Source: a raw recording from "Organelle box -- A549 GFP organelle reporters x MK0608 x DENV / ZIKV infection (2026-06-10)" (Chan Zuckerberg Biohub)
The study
Live A549 human lung adenocarcinoma cells carrying a GFP organelle marker and an mCherry virus reporter are imaged in 3D every 6 h on a spinning-disk confocal, uninfected or infected with dengue or Zika virus, with the viral replication inhibitor MK-0608 or its solvent DMSO.

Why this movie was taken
It is one of 16 fields of the Zika-infected, DMSO (vehicle) condition, well C5; the others with this marker are uninfected or infected, with DMSO or 30 µM MK-0608. Top left: GFP-TOMM20 (mitochondrial outer membrane). Top right: label-free phase, one plane. Bottom left: mCherry pAL17, a ZIKV translocation sensor; from general knowledge, not the record, such sensors are anchored in the endoplasmic reticulum and move to the nucleus if cut by the viral protease. Bottom right: merge, GFP green, mCherry magenta. Four frames, 0, 6, 12 and 18 h after the first; filming began a few hours after virus was added, dose not given. 0.352 µm per pixel. GFP is a maximum projection that may miss part of the cell depth. Display uses gamma 0.7 and fixed contrast; bright parts can saturate. Bleaching, drift and focus are uncorrected, and cells can move, divide or detach unseen between frames.

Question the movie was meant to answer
Do the sensor's location and brightness, the mitochondrial network or the cells' appearance change over 18 h in this infected, vehicle-treated well, and in which cells?

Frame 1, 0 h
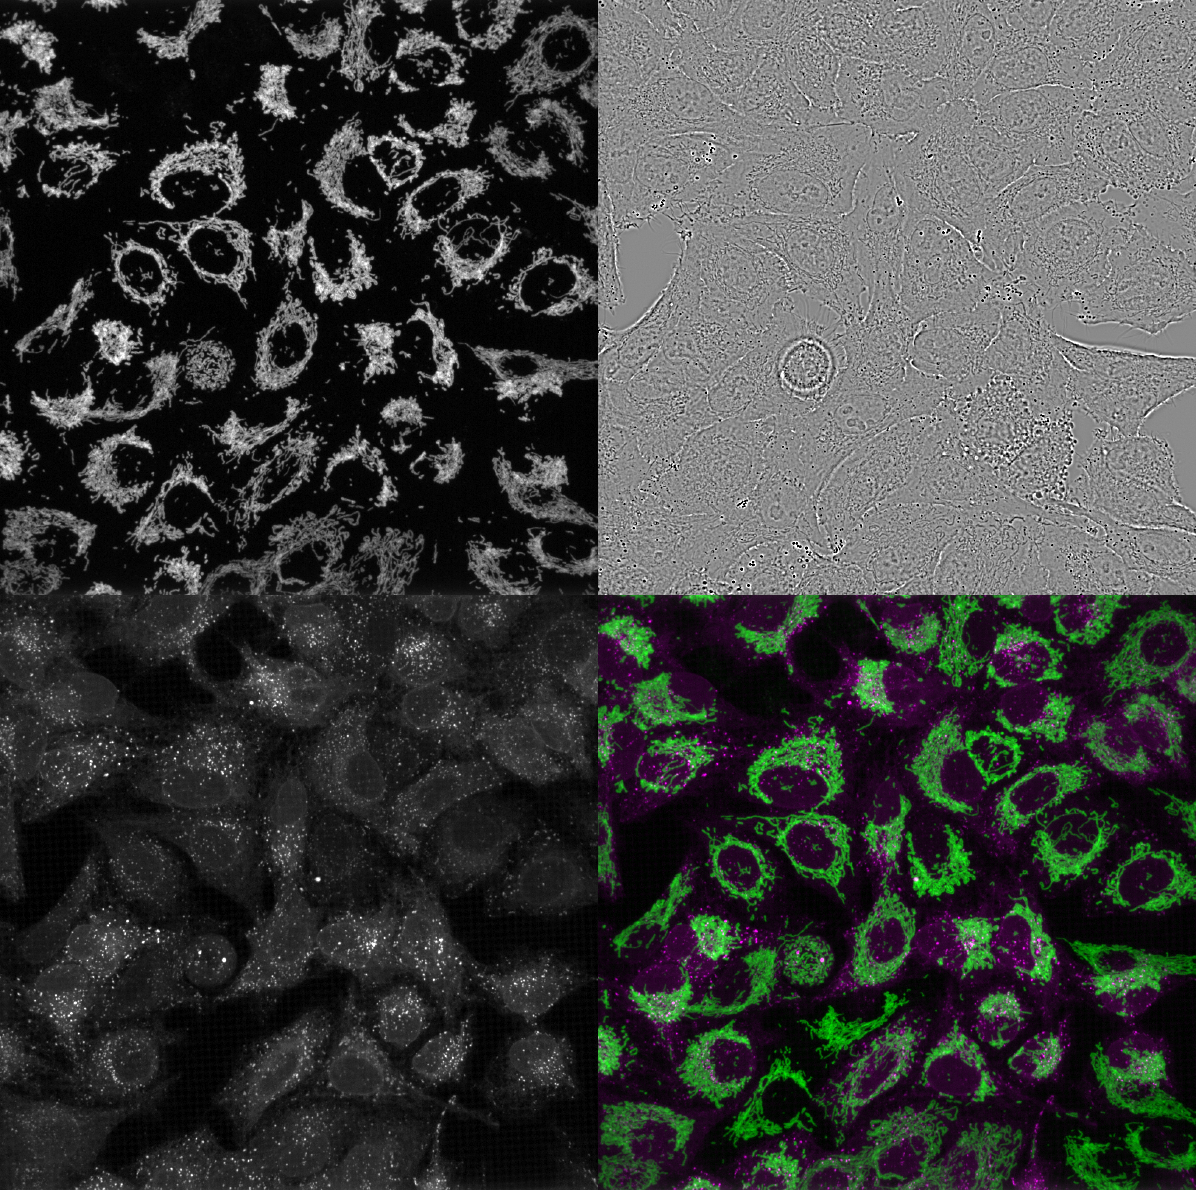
These A549 cells are a flat, nearly confluent epithelial-type sheet, probably early in Zika infection. Zika translates its polyprotein at the ER, where the viral NS2B-NS3 protease cuts it and membranes are remodelled for genome replication. The pAL17 sensor should exploit that cut: intact it stays on the ER, cleaved it frees mCherry to enter the nucleus, so rising nuclear signal relative to cytoplasm would report protease activity cell by cell. DMSO leaves replication unblocked.

Most cells look healthy and spread. TOMM20 outlines long, tubular mitochondria packed around or to one side of each nucleus, with few reaching the cell edge, so there is no widespread fragmentation. One rounded cell has short mitochondria scattered through its whole volume and thin fibres still tethering it to the substrate, probably because it is in mitosis, when mitochondria normally fragment. Another region is crowded with phase-dense granules or vesicles, of unclear cause.

The sensor varies between cells and appears as a diffuse haze plus many puncta near the nucleus, possibly mCherry that survives in lysosomes. Some nuclei are faintly visible, but none stands out strongly, so widespread cleavage is not evident. Without a viral stain, I cannot say which cells are infected.

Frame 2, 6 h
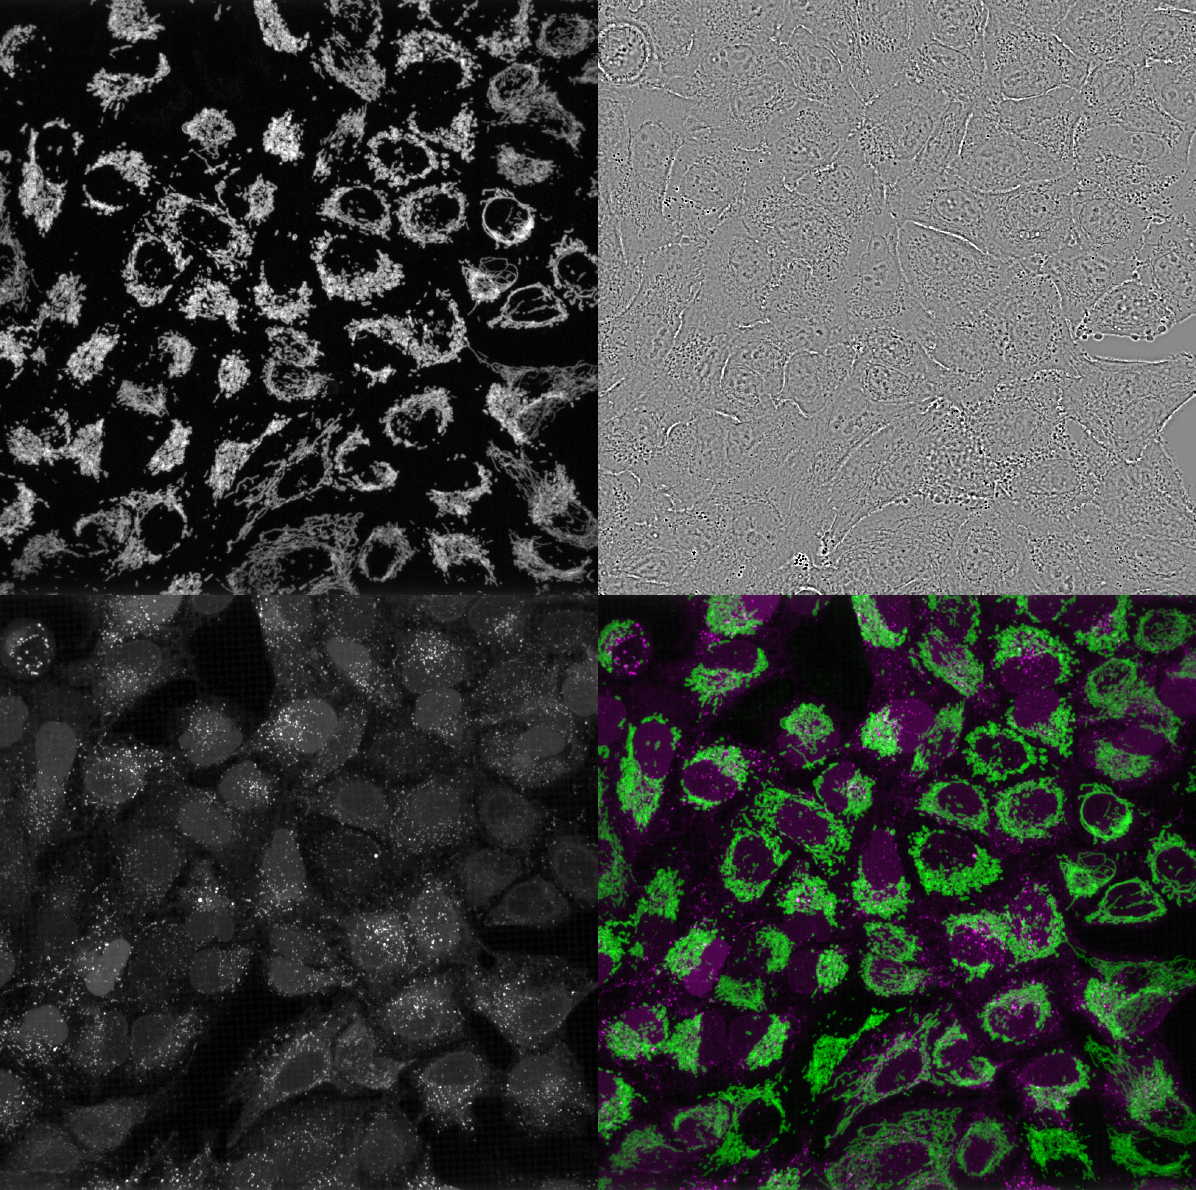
Zika's protease has probably become active in a large subset of cells. Several nuclei now fill smoothly with sensor mCherry and outshine their own cytoplasm, as expected if NS2B-NS3 is cutting pAL17 free from the ER. Because this is a shift in location within single cells, bleaching alone would not explain it, and two uninfected fields given the same solvent show no such filling over the same interval. A similar ER-anchored reporter in dengue-infected cells began moving to the nucleus about 8 h after infection (PMC9640912). Perinuclear puncta persist; they are just as plentiful in uninfected cells, so they are not a sign of cleavage.

Mitochondria have also shortened: in many cells the long TOMM20 tubules have become short, thicker rods and beads, still gathered around the nucleus. Fission outpacing fusion, with some swelling, would do this. A few cells, such as the elongated and large spread ones near the lower edge, keep long tubules, and their nuclei are little or no brighter than the cytoplasm. That pairing hints that infection drives both changes, but uninfected cells carry a comparable share of short rods at this time, so the mitochondrial change cannot yet be credited to Zika.

The sheet stays attached and has closed its left-hand gap, so there is no widespread death. One different cell is now rounded, either dividing or detaching.

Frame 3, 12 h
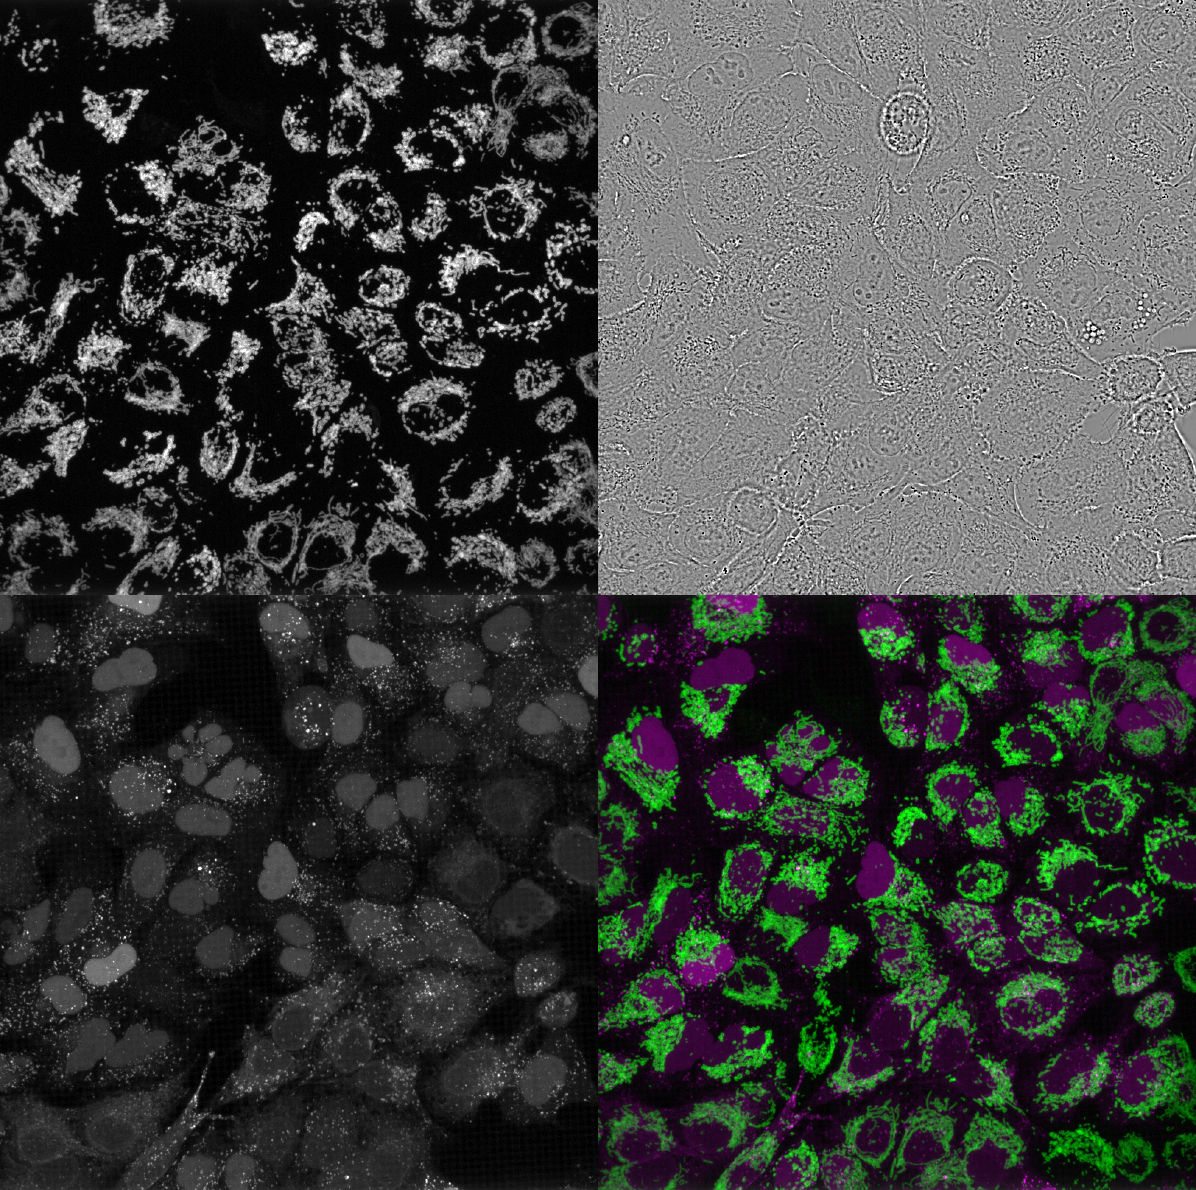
Sensor cleavage has probably spread and accumulated: by now most nuclei hold mCherry more brightly than their cytoplasm, roughly threefold in the typical cell, whereas at 6 h the contrast was weaker and in fewer cells. The surrounding haze has dimmed while nuclei brightened. In uninfected fields the haze rises instead, so relocation fits better than extra expression or bleaching. A minority, including neighbours toward the right edge, a pair at lower left and a pair near the bottom, keep dark or unremarkable nuclei, suggesting later, weaker or no infection.

Mitochondria mostly lie as short rods, beads and some small rings, and the share in small fragments has risen further since 6 h, so shortening is still under way. The bottom pair retains longer tubules; it sits where one large tubular cell lay at 6 h and may be its daughters. Some right-hand cells have beaded mitochondria without a bright nucleus, while toward the upper right long tubules lie around two sensor-filled nuclei, unless cells overlap there. The earlier pairing therefore weakens in both directions.

Two neighbouring cells now have deeply lobed nuclei, one a rosette of about six lobes around a core of sensor puncta. At 6 h nuclei in these places were single with at most shallow notches, so the lobes formed within this interval, by interphase deformation or an unseen failed mitosis. One cell is newly rounded, two small adjacent round cells may be recent daughters, and one cell contains bright vacuoles. Most of the sheet remains attached.

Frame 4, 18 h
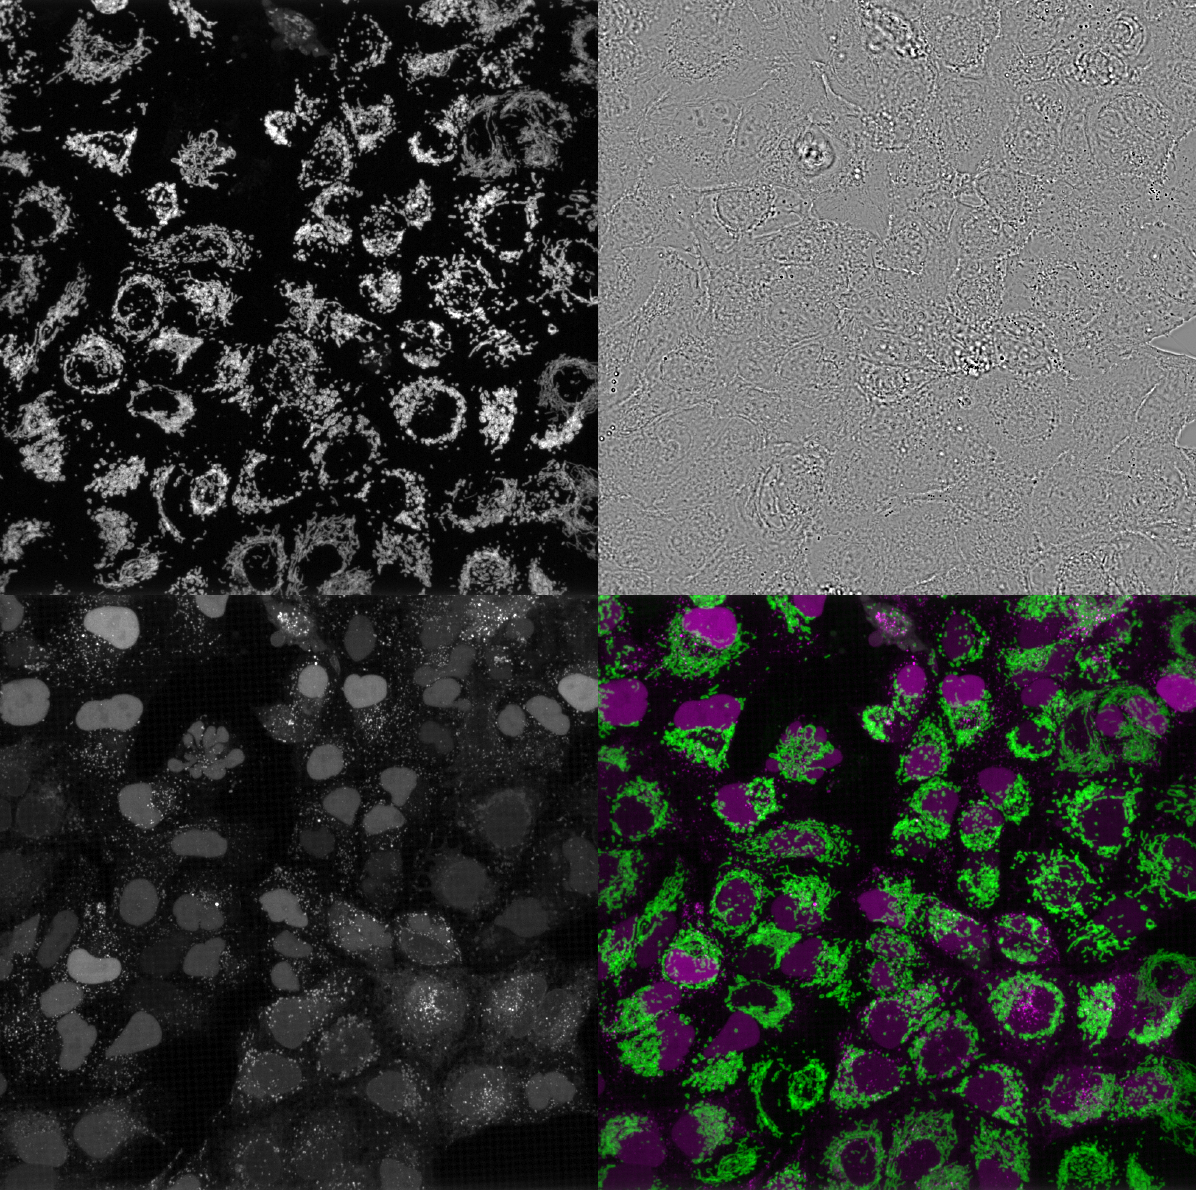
Sensor cleavage has probably continued, with accumulation and some late recruits. Most nuclei still outshine their cytoplasm, more sharply than at 12 h, largely because the cytoplasmic haze has faded further; the brightest lie mainly in the upper part of the sheet. The lower-left pair and a right-hand cell, dark-nucleated at 12 h, now show nuclei brighter than their surroundings, so onset remains asynchronous. The bottom pair still combines long TOMM20 tubules with unremarkable nuclei, so those cells may be uninfected or late.

Mitochondria elsewhere are short rods, beads and small rings, many now separate from one another. The large cell toward the upper right keeps long, curving tubules around two sensor-filled nuclei, as at 12 h. Unless cells overlap there, cleavage does not require fragmentation.

The rosette nucleus has become more divided, to about ten lobes around looped mitochondria and central sensor puncta, and its cell now has a compact, round centre. Continued lobing without a rounded stage in view fits progressive deformation, perhaps a centrosome-centred pull, though division between frames could be missed.

Limited death may be starting. Granular, phase-dense clumps coincide with faint, diffuse TOMM20 signal at the top and mid-sheet, the latter where a compact cell with beaded mitochondria lay at 12 h. The rosette's lobed neighbour has gone from view and a small gap lies beside its former place; a spindly sensor-bright cell has also gone. Most cells stay attached. Whether Zika causes these losses is not shown here.

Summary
Zika makes its proteins as one polyprotein at the ER, where NS2B-NS3 protease helps cut it apart. The pAL17 sensor probably reports that activity: cleavage should free mCherry from the ER and let it enter the nucleus. At 0 h the sensor was mostly cytoplasmic haze and perinuclear puncta, nuclei were about as bright as cytoplasm, and TOMM20 outlined mainly tubular mitochondria. By 6 h several nuclei outshone their cytoplasm (median ratio near 1.8 in hand-placed nuclei). By 12 h most did (about 3), and at 18 h the contrast was sharper still (about 4.6), with a few late recruits. Cytoplasmic haze fell by roughly a quarter over 18 h, whereas it rose by over a third in two uninfected DMSO fields, so relocation explains the loss better than bleaching. Mitochondria shortened progressively rather than in one early step, with exceptions. Most cells remained attached; a few degenerating-looking clumps, lost cells and a small gap at 18 h suggest limited late damage. Protease activity therefore probably rose asynchronously while the sheet largely survived.

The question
Largely answered for the sensor. Its location clearly changes: nuclear signal appears in a subset at 6 h, dominates at 12 h and sharpens by 18 h. A second field of this well does the same, two uninfected DMSO fields show no comparable filling, and one infected MK-0608 field fills later and in fewer cells. That pattern fits replication-dependent cleavage and argues against DMSO or imaging as the sole cause. MK-0608 is a viral polymerase inhibitor active on Zika (PMC4862633). Cells near the lower edge and parts of the right side respond weakly, late or not detectably. Mitochondria are less clear-cut. The share in small fragments rises through 18 h in both infected DMSO fields and modestly exceeds the uninfected fields only late, but uninfected cells also hold many short rods and the difference depends on how fragments are defined. The match with sensor relocation is imperfect: some beaded cells lack bright nuclei at 12 h, and a large cell appears to keep tubules beside bright nuclei at 12 and 18 h. Overall appearance changes little beyond local rounding, nuclear lobing and possible death. Only one well per condition was compared, there is no viral stain, and total sensor per cell was not measured.

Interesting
First, many sensor-filled nuclei are bean- or heart-shaped at 12 and 18 h, some with mitochondria or puncta beside the indentation. In other work a ring-shaped Zika replication compartment, with microtubules and the centrosome at its core, bends the nucleus into a bean shape (PMC8699624). The other infected DMSO field also has strongly lobed nuclei. I am confident of the shapes, unsure of the cause, because unfilled nuclei in uninfected cells are harder to outline. Measure nuclear concavity with a DNA dye in all conditions, and stain for NS3, dsRNA and microtubules.

Second, one nucleus that was single at 6 h is a rosette of about six lobes at 12 h and about ten at 18 h, with sensor puncta at its hub; a lobed neighbour disappears by 18 h. Progressive lobing favours a centrosome-centred pull on an interphase nucleus, but failed mitosis is possible, since Zika can cause extra centriolar foci and multipolar spindles in some cell lines (PMC5303270). Image DNA and centrosomes every few minutes, and count such nuclei in uninfected wells.

Third, weak responders seem grouped toward the lower right, and some cells respond only at 18 h. Local spread of infection, uneven sensor expression or clonal resistance could explain this; I have low confidence, since illumination may vary. Map nuclear-to-cytoplasmic ratios across all fields, then stain viral envelope protein in the same cells.

